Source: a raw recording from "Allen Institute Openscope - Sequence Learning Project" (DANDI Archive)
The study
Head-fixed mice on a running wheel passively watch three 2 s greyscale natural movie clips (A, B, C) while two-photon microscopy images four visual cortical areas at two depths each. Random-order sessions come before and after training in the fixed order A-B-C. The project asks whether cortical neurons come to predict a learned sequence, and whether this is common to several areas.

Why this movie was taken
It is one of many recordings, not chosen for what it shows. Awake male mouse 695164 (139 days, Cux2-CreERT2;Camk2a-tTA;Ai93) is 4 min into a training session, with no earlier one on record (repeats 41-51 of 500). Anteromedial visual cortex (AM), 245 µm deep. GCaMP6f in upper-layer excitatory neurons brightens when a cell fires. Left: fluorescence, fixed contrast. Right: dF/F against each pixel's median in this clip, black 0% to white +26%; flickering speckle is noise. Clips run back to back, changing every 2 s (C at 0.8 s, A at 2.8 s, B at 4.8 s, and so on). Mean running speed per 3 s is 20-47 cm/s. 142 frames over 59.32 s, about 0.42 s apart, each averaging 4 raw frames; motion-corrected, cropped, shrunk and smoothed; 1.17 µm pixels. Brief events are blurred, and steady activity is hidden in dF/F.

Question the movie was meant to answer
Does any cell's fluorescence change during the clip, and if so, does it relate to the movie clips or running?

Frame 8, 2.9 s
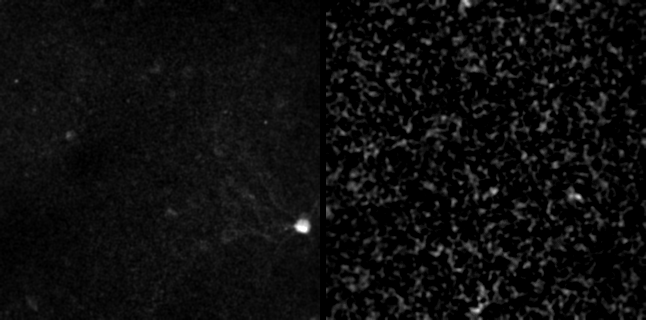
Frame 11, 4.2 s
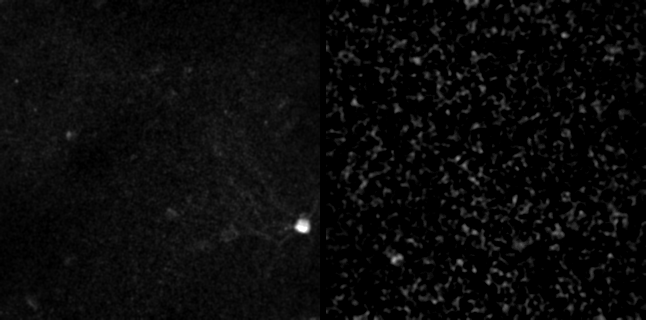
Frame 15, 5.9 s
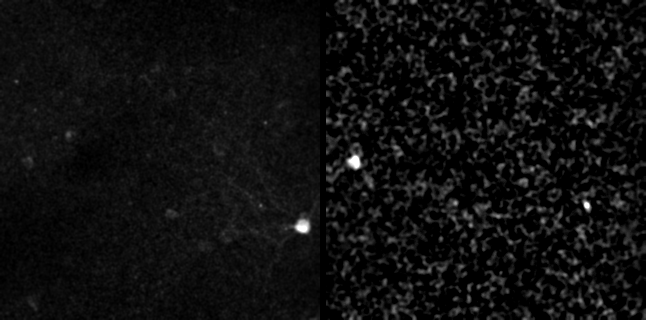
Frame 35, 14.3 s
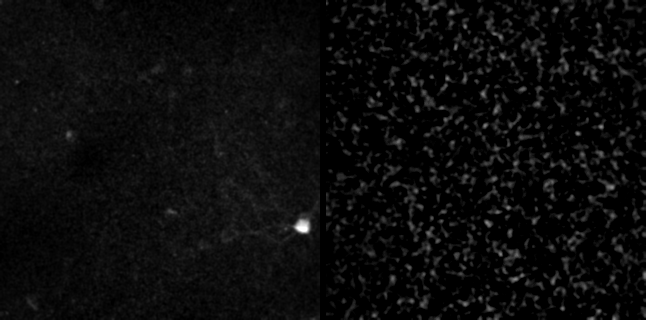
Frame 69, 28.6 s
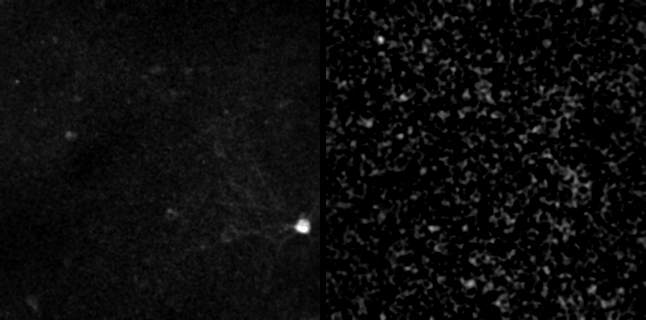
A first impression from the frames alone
C-responsive neuron also gives a small event in most B clips, so B looks weak but reliable and C strong but unreliable. Frames: besides strong C events near 2, 8, 13.9, 32, 43.8 and 56 s, the kymograph shows a stronger B event near 12 s and dimmer ones near 6.3, 24, 29.5, 36, 42, 47.5 and 54 s. All are about 0.7-1.5 s into B, and only B at 16.8 s lacks one. Small B events appear in cycles where C then fails (24 and 47.5 s). The notes mention only scattered weak B events. Inference: B and C may share a feature at similar clip times, or the B event may be a weak learned lead-in to C, with C gated by state. The dim events are near noise, and the 24 s event seems to shift position, so a neighbouring out-of-focus B cell could contribute.

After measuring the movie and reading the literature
One neuron: small B responses, larger intermittent C responses
In one minute of recording from a mouse visual area, one nerve cell gave large responses in 6 of 10 showings of one movie clip and small ones in 3 to 8 of 9 showings of the clip before it, depending on how strictly a response is defined, and nothing shows that it had learned the sequence.

First, what could not be established. The claim that B is reliable and C unreliable does not hold. C responds in 6 of 10 clips under every criterion for the main ROI, whereas B goes from 8 of 9 to 3 of 9 with the noise estimate and threshold, and the best case does not differ from C (Fisher p=0.30). A shared visual feature could not be tested without the clips. The B response is not clearly present in either other movie of this field.

What is seen is one soma in one minute with B-locked activity. B peaks are mostly 5-12% dF/F with one of 20%; successful C peaks are 17-34%. B exceeds A (p=0.002), survives shuffling with C removed even without its largest event (p=0.00015), and exceeds all 400 random ROIs. It is in the left-panel fluorescence, the surround is flat, and frames shift by no more than 0.25 px. Averaging is contiguous, so it could blur or split events but not create B locking or erase C. Events also occur elsewhere, notably 13.8% early in A at 39.1 s.

Both responses centre about 1.1 s into their clip. The weak-B footprint matches C (correlation 0.94) and every part of the soma shows B, favouring one cell. Yet event shape varies, mostly among C events, so a second overlapping source stays at 15-20%.

Registration re-finds the site on two later days. In random order on day 144, C exceeds 3 SD in 3 of 8 clips, with A 0 of 8 and grey 0 of 10; two of the three follow A, so a preceding B is not required. B is 0 of 3 at 2 SD, with one borderline event, and both C clips after grey fail. On day 143, stationary and late in training, the cell is silent; stillness and training are confounded.

A learned lead-in is unlikely: this is the first recorded training session and B size does not predict C. Running tracks C here (rho 0.71), but that depends on lag (0.28-0.71) and is absent on day 144 (rho 0.28, p=0.50). Focus measures do not differ significantly between C successes and failures, though one landmark rises with C.

The nearest opened paper, PMC10619982, reports that AM-PM neurons typically have several movie fields; PMC8397750 shows gain varying partly independently among episodes of one V1 neuron. What is left is one more example.

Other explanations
1. Two overlapping sources (neighbour or out-of-focus process), 15-20%. For: left-right index of C events runs from -0.34 +/- 0.06 (56 s) to +0.10 +/- 0.06 (7.6 s); B at 23.6 s +0.23 +/- 0.13, A at 39.1 s +0.19 +/- 0.13. Against: the split runs within C, and every part of the soma shows B. Errors are slight underestimates for bright frames.
2. Learned lead-in to C, about 5%. For: B precedes C here; C fails after grey in 2 of 2 on day 144. Against: first recorded training session; B size does not predict C; C fires after A on day 144; nothing at repeats 421-431, though the mouse was stationary. The decisive test, B before other clips, has only 3 trials.
3. Running gates C and not B, added factor, about 20%. For: C peak against running rho 0.71, p=0.02, n=10; B rho 0.01; silence when stationary. Against: the value is best of several lags, 0.28-0.71 with p 0.02-0.43; C fails at 31 and 37 cm/s; day 144 rho 0.28, p=0.50, n=8, with a 7.8% event at 4 cm/s.
4. Focus change making C fail: not supported, not excluded. Frame match p=0.91; four landmarks p 0.11-0.91, but one rises with C peak, rho 0.64.
5. Noise as a whole, about 2%; individual 5-6% events may be noise. Neuropil or in-plane motion, about 3% (ring within 0.5%; shifts at most 0.25 px).

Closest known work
Nearest opened: PMC10619982 (passages; Purandare and Mehta 2023). Same: AM-PM neurons respond at several separate movie moments, mean 6.3 fields per cell, with tuning intact in immobile mice. Differs: spikes, one 30 s movie, no A-B-C training.
PMC8397750 (passages; Xia et al. 2021). Same: two-photon L2/3 movie responses are sparse, precisely timed episodes, and episodes within one neuron change gain in only weakly correlated ways. Differs: V1, GCaMP6s, across weeks.
Abstracts only: PMC8967903 (running effects vary in sign across areas), PMC10849505 (V1 sequence learning, activity at omissions), PMC12796763 (locomotion and speed encoding in medial areas).
Left as new: only one AM cell's pair of responses to these clips.

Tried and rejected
Noise: rejected for B as a group by shuffles and 400 random ROIs. Separate B cell: no B-specific location, but within-soma heterogeneity remains. B predicting next C, previous C predicting B: not significant. B more reliable than C: not supported. Running: lag-dependent here and absent on day 144. Recentred ROI on day 144: C stays significant, B borderline p=0.04-0.05, and 0/3 at 2 SD.
Withdrawn from my first draft: that day-144 C events follow grey; both C clips after grey failed.
Different-mouse movies not opened, as the cell cannot be there.
Processing: the 4-frame averages are contiguous (568 raw frames for 142), so a C transient could be split between frames but not lost. Blurring can lower peaks, and the 0.42 s step limits the timing match. Median-baseline dF/F and display clipping did not create the B events, which are in the left-panel fluorescence. Single-plane imaging cannot exclude tissue above or below. The 59 s excerpt limits all counts.

